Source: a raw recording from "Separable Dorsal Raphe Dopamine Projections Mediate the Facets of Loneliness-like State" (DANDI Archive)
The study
The authors ask how dorsal raphe dopamine input and social isolation affect the way central amygdala neurons represent social and non-social stimuli. DAT-Cre mice expressing ChrimsonR (red-light-gated channel) or tdTomato (control) in dorsal raphe dopamine neurons were imaged in a three-chamber arena: 5 min exploring, then 10 min with an unfamiliar juvenile mouse under one cup and a new object under another. Sessions were run group-housed, with or without red light, and after 24 h isolation.

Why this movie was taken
It is one session of that collection, not chosen for its content. Male C406 (ChrimsonR, intermediate rank), isolated 24 h, red light off, freely moving. One-photon miniature microscope through a GRIN lens; GCaMP7f brightens with activity. Left: band-pass-filtered, motion-corrected fluorescence. Right: same field minus each pixel's 25th percentile in the clip. An outer ring is the lens rim and can flicker with motion; dark halos round active cells come from the filter. The 59.7 s excerpt starts 8.7 min into a 16 min recording, by protocol with juvenile and object present; approach times are not given. 200 frames, each averaging 6 raw frames (about 0.3 s). Scale not recorded; orientation may be rotated or mirrored.

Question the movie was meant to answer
Which central amygdala neurons change activity, when and where, during a social test after isolation?

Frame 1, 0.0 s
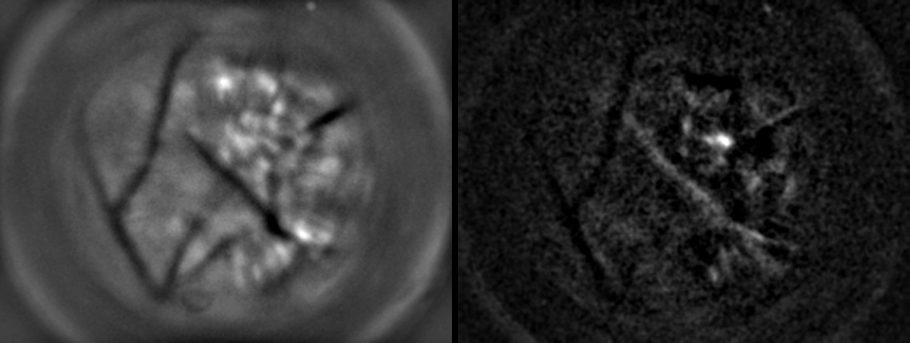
The central amygdala is a mostly GABAergic nucleus whose neurons inhibit one another and project to brainstem, hypothalamic and extended amygdala targets, so which cells fire helps decide whether an animal approaches, avoids or freezes. Dorsal raphe dopamine neurons innervate it. In other work they respond more strongly to a first social contact after 24 h of isolation than in group-housed mice, and they are needed for the rebound in social seeking; their terminals here also release glutamate (PMC4752823). Here the red light is off, so any dopamine reaching these cells is the isolated mouse's own, and the test is how the neurons respond with a juvenile and an object available. GCaMP7f reports the calcium that enters as a neuron spikes, and its signal outlasts the spikes by some hundreds of milliseconds.

At this moment activity is sparse. One neuron, or two touching neurons given the dimmer shoulder, stands well above its own baseline in the middle of the labelled cluster, while a few neighbours are weakly raised. Many other somata are bright only in the filtered image, which probably reflects indicator level, resting calcium or focus rather than current firing. Blood vessels cross the tissue as dark branching lines because haemoglobin absorbs light, and resolvable cells crowd to one side of them. The pale vessel line in the baseline-subtracted view is more likely slight tissue movement or a blood-volume change than neural activity.

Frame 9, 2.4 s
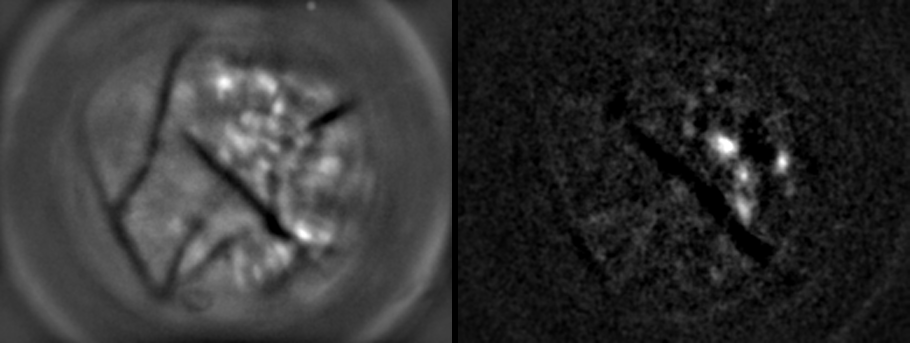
A small group of central amygdala neurons is now active together, where one dominated before. The central neuron keeps its calcium raised throughout and brightens further, which points to continued or repeated spiking, since a single brief burst would be fading by now. Between it and the large vessel two neurons join at different times: the nearer one climbs steadily from about 0.6 s, while the one next to the vessel stays quiet until about 2.1 s and then rises within two or three frames. Another cell across the cluster also jumps at 2.1 s and is sharp by 2.4 s. Most labelled neighbours stay near baseline, so this is selective recruitment.

Shared excitatory input, or release from local inhibition, could recruit these cells, and the near-simultaneous jump of the last two fits a common trigger; the movie cannot separate the two or tie them to the juvenile. The large vessel goes from pale to dark along its whole length with little sideways shift by 2.4 s, which fits a focus or blood-volume change better than sideways movement. A focus change could sharpen the spots, but not easily explain such a selective, staggered rise.

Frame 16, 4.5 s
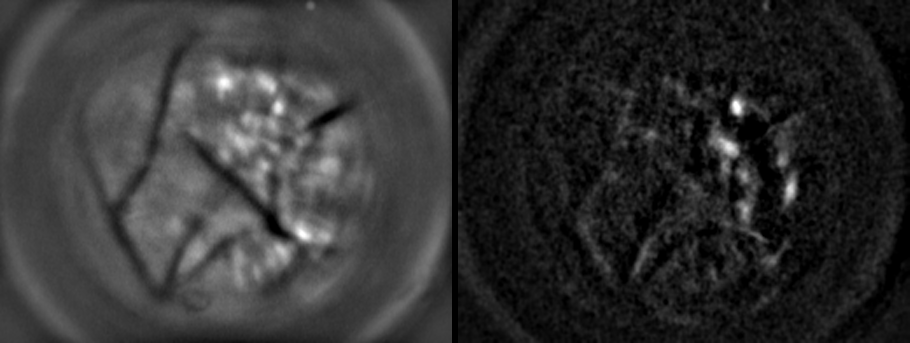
The active group is changing membership: two more central amygdala neurons join while earlier ones decline. A neuron near the short vessel goes from a faint trace at 2.7 s to a sharp peak by 3.0 to 3.6 s. Across the cluster, a second cell brightens over about the same second, just as its neighbour, the cell that lit up at 2.1 s, fades. The two spots by the large vessel dim after about 3.0 s, and the central neuron is weaker by 4.5 s. Quick rises and slower declines fit bursts of spiking followed by calcium clearance.

Staggered onsets suggest that inputs reach these cells at different times, or that their thresholds differ. Mutual inhibition could help the newcomers displace others, but overlapping activity does not show it, and the dark gaps between cells are probably filter halos.

The large vessel's darkening vanishes by 3.6 s, and several vessel edges appear together at 4.5 s, strengthening the case for tissue movement.

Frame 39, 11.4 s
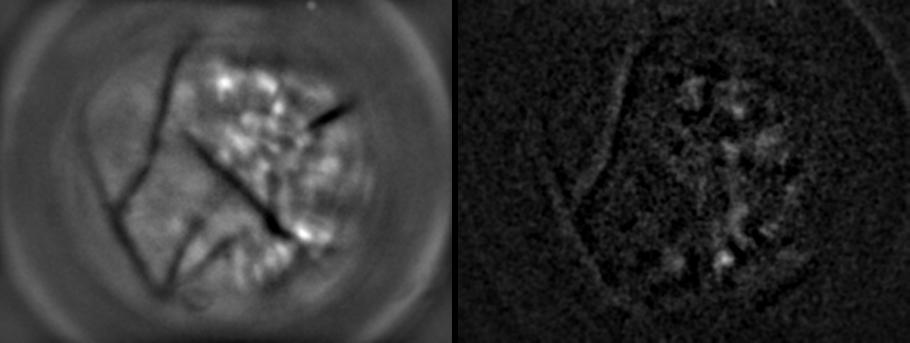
The active central amygdala group is winding down over several seconds. The central neuron rebounds to a strong peak at 5.7 to 6.0 s, so its dip at 4.5 s was only a pause, then declines to about a third of that level by 11.4 s. The neuron near the short vessel and the one across the cluster weaken together with it over about six seconds. GCaMP7f usually fades faster than this after a brief burst, so firing probably tapered rather than stopped at once, although heavy calcium loading can slow clearance. This shared decline suggests waning common drive, and argues against newcomers silencing the earlier cells. The dark gaps shrink as these neurons dim, supporting the halo reading.

By 11.4 s a cell beyond the large vessel, in a group quiet until now, has been recruited, with a weaker neighbour beside it. Its signal climbs from about 10.5 s and is already clear at 11.1 s, when few vessel edges are visible. The paired light and dark edges at 11.4 s show that the tissue then shifted slightly, but they follow the rise, so firing explains it better than movement.

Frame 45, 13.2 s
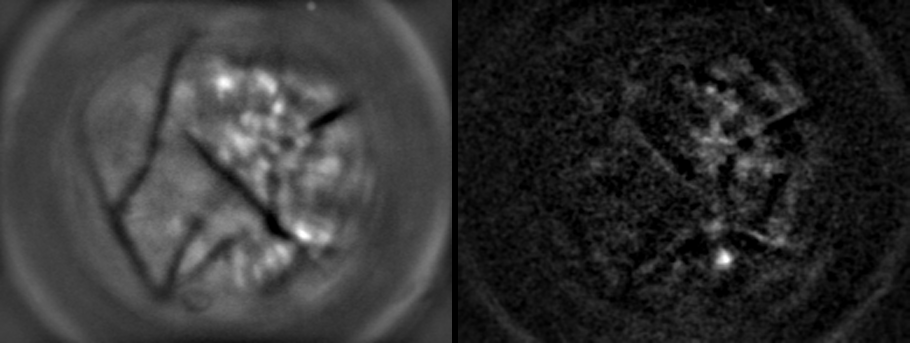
The neuron beyond the large vessel is now the most clearly active cell in the field. Its signal stays in one place and strengthens through 13.2 s while the vessel edges around it change repeatedly, which a tissue shift alone would not produce. Calcium that keeps climbing for nearly two seconds points to repeated spiking rather than one short burst. Its weaker neighbour is gone by about 12.0 s, so this is one cell's response, not recruitment of its whole group.

The previously active neurons keep fading, so activity has passed to a different cell, probably one with different inputs. Mutual inhibition need not be involved, since the earlier group was already declining.

Within the main cluster, a spot brightens at 12.0 to 12.3 s and then weakens, but it appears just as the large vessel darkens. Movement or a focus change could explain that spot and the patchy, weak signal at 13.2 s, so neither is firm evidence of firing. A second signal past the large vessel's end has also risen steadily since 12.6 s, and needs to persist to count.

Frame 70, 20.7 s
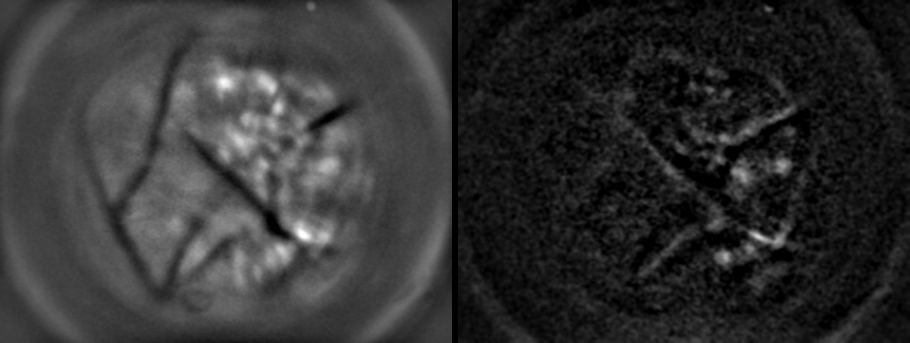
The neuron beyond the large vessel stays active for several more seconds and then winds down slowly. Its calcium peaks near 15.3 s, is still high at 16.8 s, and remains a little over half its peak at 20.7 s. A signal lasting this long since 11.4 s needs continued or repeated spiking, so the cell probably received a sustained drive that waned gradually. The cause, whether the juvenile, the object or the mouse's own movement, cannot be read from this movie.

It is not active alone. A cell past the large vessel's end also peaks near 15.3 s and falls to about half by 20.7 s. The streak beside it flickers with each vessel shift, while this signal does not and is too large for the small shifts to produce, so firing explains it better. At the far margin of the main cluster, two neighbouring neurons rise by 13.5 s and stay raised until about 18 s. Separated cells active over the same seconds fit a shared input.

As these fade, two compact spots appear between the short vessel and the end of the large one, at the sites of two neurons that joined in the first three seconds. Vessel edges change at that moment, so the pair needs to persist before it counts as recruitment.

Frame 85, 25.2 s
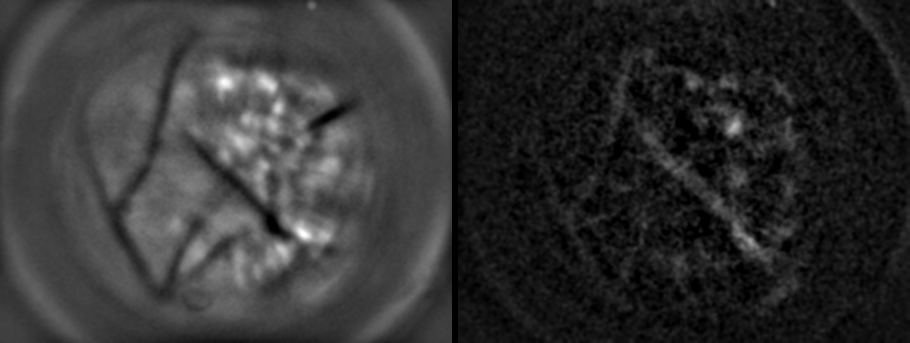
Central amygdala activity has moved back into the main cluster. The pair that appeared at 20.7 s now counts as recruitment, because both neurons stay in place at 21.6 s, when most vessel edges vanish. They lie where two neurons lit up in the first three seconds: the inner site matches closely and the outer one probably does, so the two have been recruited together twice, which suggests an input they share. They do not act as a unit, though. The outer one peaks at about 21 s and is down to a low level by 24 s, while the inner one, weaker at its peak, declines more slowly and lingers at about half its peak at 25.2 s. Overlapping input with different strength or duration could explain this.

A third neuron, at the inner end of the short vessel, brightens from 21.0 s, is strong by 21.6 s and remains raised at 25.2 s, though its level fluctuates. Calcium held for over three seconds suggests repeated spiking. It is a different cell from the one active near that vessel around 3 s, which lies more than one soma width away.

The neuron beyond the large vessel returns to near baseline. The line at that vessel's end comes and goes with the vessel edges, favouring displacement over firing. The ring at 24.6 s is too brief to interpret.

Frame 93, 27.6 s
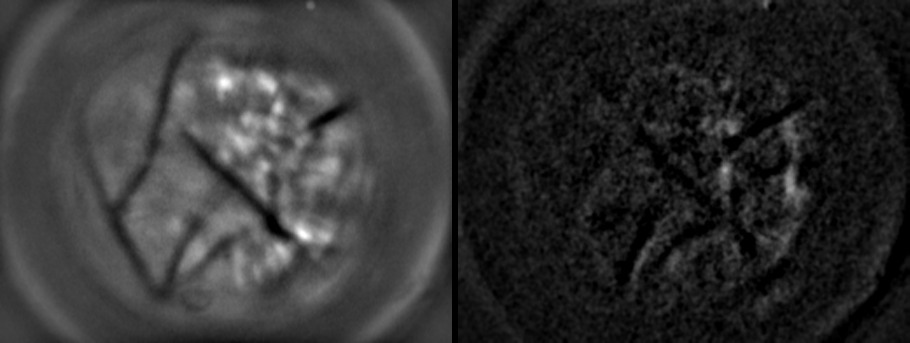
The neuron at the inner end of the short vessel remains the main active cell, although its response is tapering. Its calcium stays raised in the same place from 25.2 to 27.3 s, which, added to its earlier activity, fits several seconds of continued or repeated spiking. Its sharpest drops, at 26.1 and 27.6 s, come as vessel edges shift across the field, so part of the fluctuation noted earlier may be displacement rather than pauses in firing. The inner member of the earlier pair stays faintly raised until 27.3 s, which could be low-rate firing or slow calcium clearance, and is weaker at 27.6 s.

At 27.6 s a different site, about one soma width from that inner cell on its large-vessel side, looks sharper, and a patch brightens along the cluster's outer border. Several vessels darken and the lens rim changes in the same frame, so the tissue probably moved or changed focus, perhaps with the mouse's head. Neither signal yet counts as recruitment, and the border patch, only faint at 27.3 s, needs to outlast the movement.

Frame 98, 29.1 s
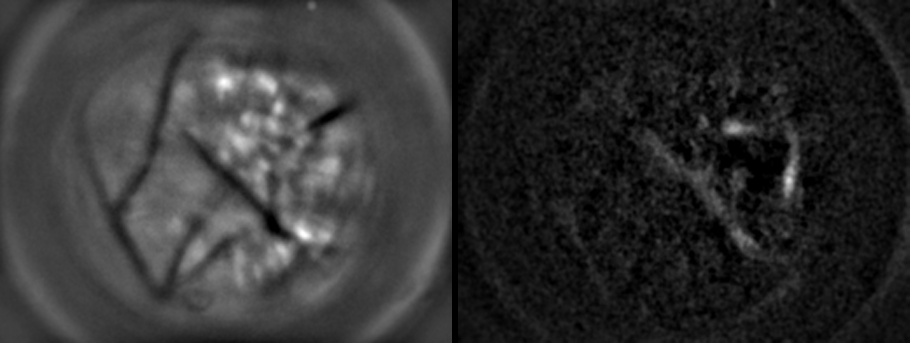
A neuron, or a few adjoining cells, along the cluster's outer border has now joined the active set. The border signal was tentative at 27.6 s, but it stays in place, peaks at 28.2 to 28.8 s and is still strong at 29.1 s while the large vessel switches from dark to pale, so one displacement is a poor explanation. Calcium held for about 1.5 s fits continued or repeated spiking. The brightest part lies close to the cell that lit up across the cluster at about 3 s, so this is probably that neuron used again. Its elongated shape probably reflects adjoining cells or distortion near the lens edge. The widening dark area inside it is at least partly filter halo, so it does not show that neighbours are being inhibited.

The neuron at the inner end of the short vessel keeps an uneven, slowly falling signal, dipping at 28.8 s and brighter again at 29.1 s. The border site rises while this cell is well past its own peak, so the two overlap without sharing an onset. The brief spot near the pair's inner cell has faded by 28.8 to 29.1 s, and it tracked vessel movement, so it was probably not firing.

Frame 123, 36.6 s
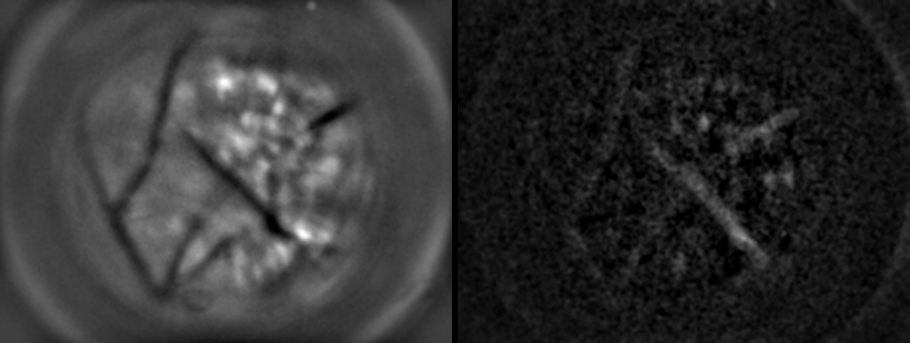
The active central amygdala group changes members again, then winds down. A cell deeper in the cluster, only faint at 29.1 s, reaches its full brightness by 29.7 s, a fast onset that fits a burst of spikes. It stays in place through 33.0 s despite shifting vessel edges and takes about five seconds to fall by half, so it probably fired repeatedly before its drive waned. It lies more than two soma widths from the central neuron of the opening seconds, so it is a newly recruited cell. The neuron at the inner end of the short vessel fades more gradually over the same period and is near baseline by about 32 s.

From 30.3 s, and clearly by 30.9 s, another neuron lights up just inside the border site, within the area that was dark at 29.1 s. The border site is already declining, and the two then fade side by side, both weak by 36.6 s. That suggests a shared waning input, although scattered light could contribute to the match. A spot near the short vessel and a thin streak beside the brightest cell are short-lived and remain tentative.

At 36.6 s both the large and short vessels are pale along their length, fitting a focus or blood-volume change rather than neural activity.

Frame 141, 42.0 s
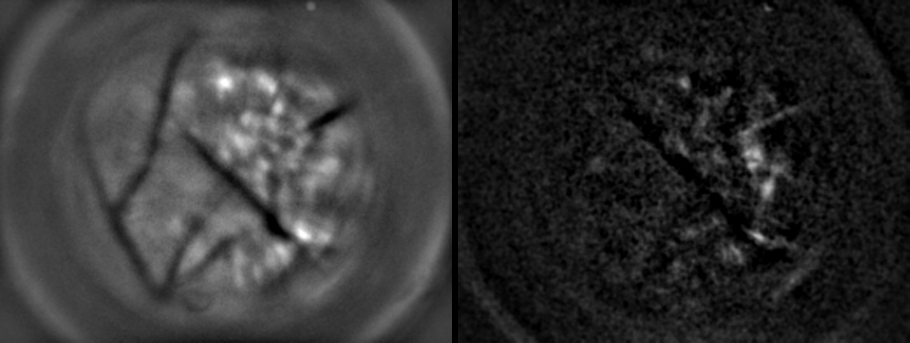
The central amygdala cluster becomes active again after its lull, with two well-separated neurons starting together at about 38.4 s. One is the brightest soma in the filtered image: it rises within two frames, peaks at 38.7 to 39.3 s, and stays moderately raised to 42.0 s. It holds its place while vessel edges come and go, and the rise is far too large for the small tissue shifts to produce, so this is a real response with a quick onset and a long tail. The other lies near the inner end of the short vessel. It climbs more slowly, is brightest from 39.9 to 40.8 s, when most vessel edges have gone, and then takes the lead, which suggests repeated spiking. It is a different cell from the one used around 21 to 29 s, more than two soma widths away. A shared onset at a distance fits a common input, with each cell responding at its own pace.

As the second cell weakens by 42.0 s, two further neurons rise beside it and farther along the cluster, both from about 41.1 s. Overlapping responses fit shared input better than a clean handover, but vessel edges return at 42.0 s, so these two remain tentative. The streak at the large vessel's end disappears at 40.2 s, again favouring displacement.

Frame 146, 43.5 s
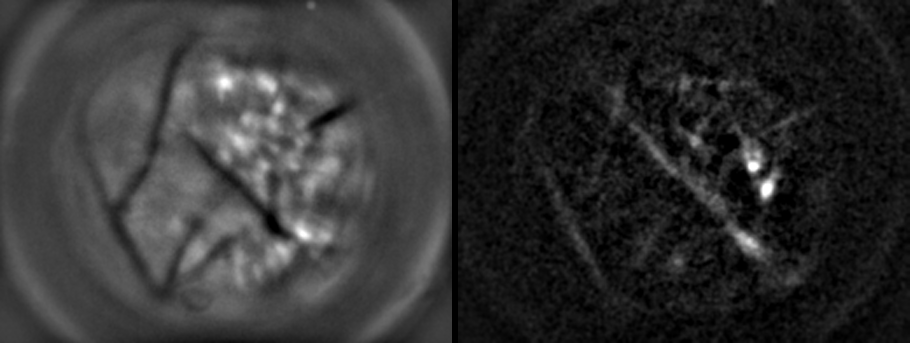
Two neighbouring central amygdala neurons are now being driven together, and both responses are still growing. The cell farther along the cluster, tentative at 42.0 s, counts as recruitment: it stays in place and brightens through 43.5 s while the large vessel goes from dark, to nearly invisible at 42.6 s, to pale. Over the same period a compact soma emerges at the edge of the broader patch near the short vessel's inner end and becomes as bright as its partner. The dimmer part of that patch persists, and could be leftover calcium in the earlier lead neuron or a third active cell.

A rise lasting over a second suggests repeated spiking that outpaces calcium clearance. The nearly parallel climb fits shared excitation or joint release from inhibition, and gives no sign that either neuron suppresses the other. The adjacent dark gaps deepen with them, as filter halos would.

The bright end of the large vessel at 43.5 s belongs to a pale line along its whole length, so movement, focus or blood volume explains it better than firing.

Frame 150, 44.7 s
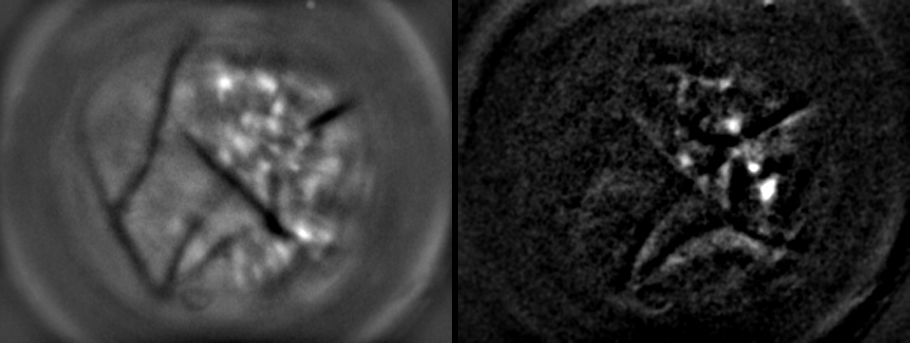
A third central amygdala neuron joins the active pair, so drive is widening within this part of the cluster. The new cell, across the dimmer patch from the pair, is faint at 43.8 s and sharp by 44.1 s, just as the pale large-vessel line largely disappears. It then holds its place through 44.7 s, so firing explains it better than displacement, and its fast onset fits a burst of spikes. It sits where the neuron at the inner end of the short vessel was active from 21 to 29 s, so that cell has been used again with different partners.

The cell farther along the cluster stays the strongest and keeps climbing, pointing to continued spiking, while its compact partner has levelled off. Three overlapping responses with staggered onsets fit shared excitation, but the third cell fired earlier without the pair, so its inputs are probably only partly shared. The patch between them is the fading lead neuron of a few seconds before, perhaps with scattered light.

Toward the large vessel another spot rises from 43.8 s and is clear at 44.1 s, before vessel edges and the lens rim shift strongly at 44.4 to 44.7 s, probably with head movement. Weak firing there is plausible; the streaks inside the cluster remain tentative.

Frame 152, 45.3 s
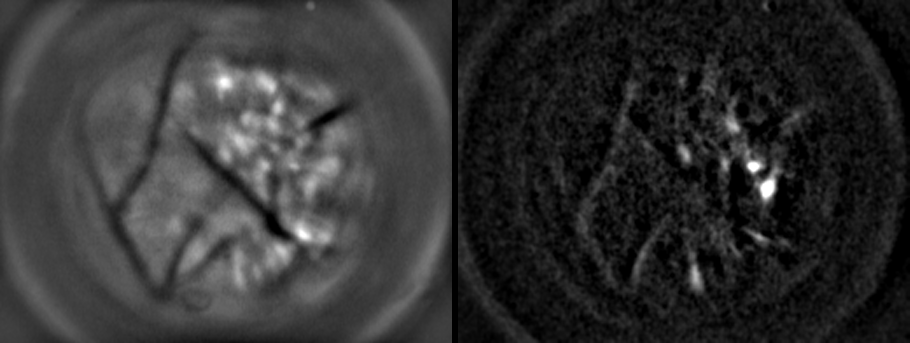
The two neighbouring central amygdala neurons stay strongly active through 45.3 s, while the third cell that joined them weakens. The pair hold their places and brightness as the pale arcs beyond the large vessel disappear and other vessel edges appear, so their signal is robust to movement. They have now been active together for well over a second, which fits continued or repeated spiking under drive that has not yet waned.

The third cell is still clear at 45.0 s but dimmer and drawn out at 45.3 s. A drop that quick is probably part displacement, although a brief burst ending would also lower its calcium. The diffuse patch beside the pair thins too, favouring scattered or out-of-focus light over a separate firing cell. The spot toward the large vessel survives the change of edges, making weak firing there more plausible.

Beyond the large vessel, an elongated signal barely visible at 45.0 s sharpens at 45.3 s. It could be a neuron in that group starting to fire, but a streak appears at the vessel's end in the same frame, so it must persist to count.

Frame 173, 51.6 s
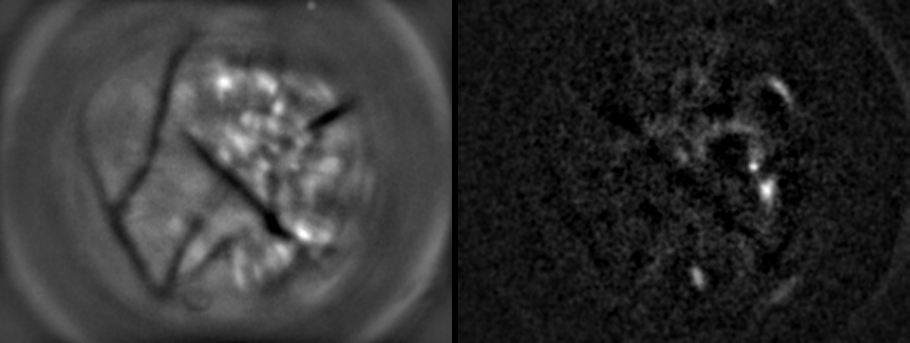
The two neighbouring central amygdala neurons stay active for six more seconds, then begin to wind down. The stronger one peaks near 46.2 s, its compact partner stays nearly level until about 48 s, and both are clearly dimmer by 51.6 s. Calcium held this long needs continued or repeated spiking, so their drive is sustained and only slowly waning.

The cell beyond the large vessel now counts as recruitment: it climbs within about a second to a peak at 45.9 to 46.2 s and stays in place after most vessel edges vanish. Its fading alongside the pair, despite the distance, fits a shared drive losing strength. It lies more than two soma widths from the neuron active there from 11.4 s, so a second member of that group has been used. The weak spot toward the large vessel also outlasts those edges as it fades, supporting low-rate firing.

The third cell's dip at 45.3 s was brief: it is strong again at 45.6 to 45.9 s, then fades and is gone by about 50.4 s. At the cluster's far margin a neuron raised around 13 to 17 s brightens at 45.6 to 46.2 s and weakens within a second or so. From about 50 s a curved signal brightens at the cluster's outer border with few vessel edges visible, probably neurons there starting to fire. The haze and arc inside the cluster remain tentative.

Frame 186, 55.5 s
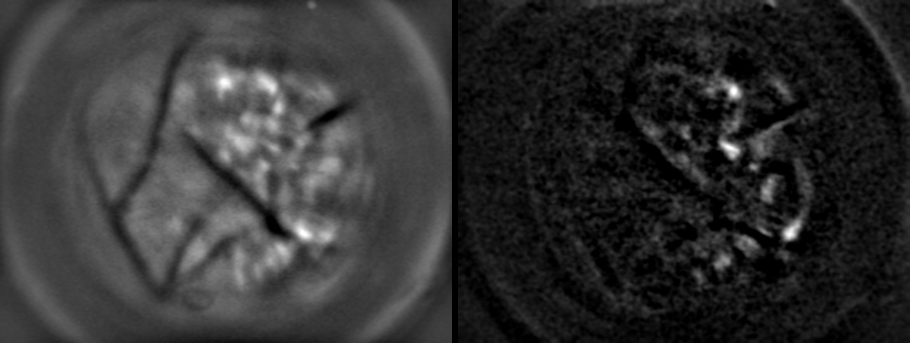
Activity is moving from the neighbouring pair in the main cluster to the group beyond the large vessel. The pair keep dimming to about a third of their peaks by 55.5 s, as expected if firing tapers and calcium clears. Beyond the vessel, the neuron that was active from 11.4 s is recruited again: it starts at about 52.5 s in the same place and is strong by 53.4 to 53.7 s, beside the fading cell that had been active with the pair. Another cell closer to the vessel follows by 54.3 s. Its level partly tracks the vessel's changes but exceeds what they produced earlier, so some firing there is likely. Their close timing suggests shared input reaching several cells of this group.

Past the vessel's end, a stronger neuron climbs steadily from 54.0 s to a peak at 55.2 s. That smooth rise is too large for the small shifts seen, so firing explains it better than displacement. The curved border signal fades slowly after 51 s, which fits firing that has tapered.

By 55.5 s two sharp spots have emerged deep in the cluster and near its border, rising from about 55 s. The deep one lies where the central neuron of the opening seconds was. The vessels and lens rim shift strongly at the same time, so both remain tentative.

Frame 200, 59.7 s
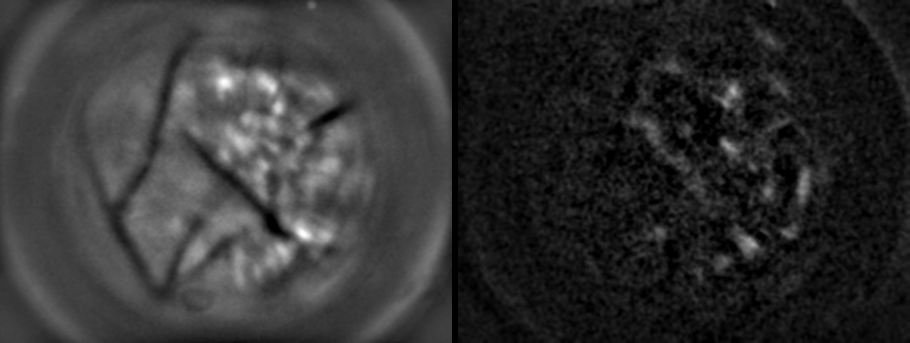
Central amygdala activity is ebbing in most of the cluster, while its outer border stays active. The two spots that were tentative at 55.5 s now look like firing neurons: both hold their places through 59.7 s as the large vessel switches between dark and pale. They dim gradually over about four seconds, longer than calcium clearance after one brief burst would usually take, so spiking probably tapered. If the deep one is the central neuron of the opening seconds, as its place suggests, that cell has been used twice within the minute. The neuron past the large vessel's end fades just as steadily, to less than half its peak.

Along the outer border, an elongated signal builds to about 58 s and persists to 59.7 s. The site just inside it is the stronger member of the earlier pair, still in its long decline, so the two have separate timing and the border cells need not be suppressing it.

Beyond the large vessel, the cell nearest it is bright at 57.0 s, dim while the vessel is dark at 57.6 to 58.2 s, and bright again from 59.1 s. Those swings follow the vessel's focus or blood volume, but the signal stays above the level such changes gave earlier, so moderate firing probably continues beneath them. The neuron used again from 52.5 s keeps fading.

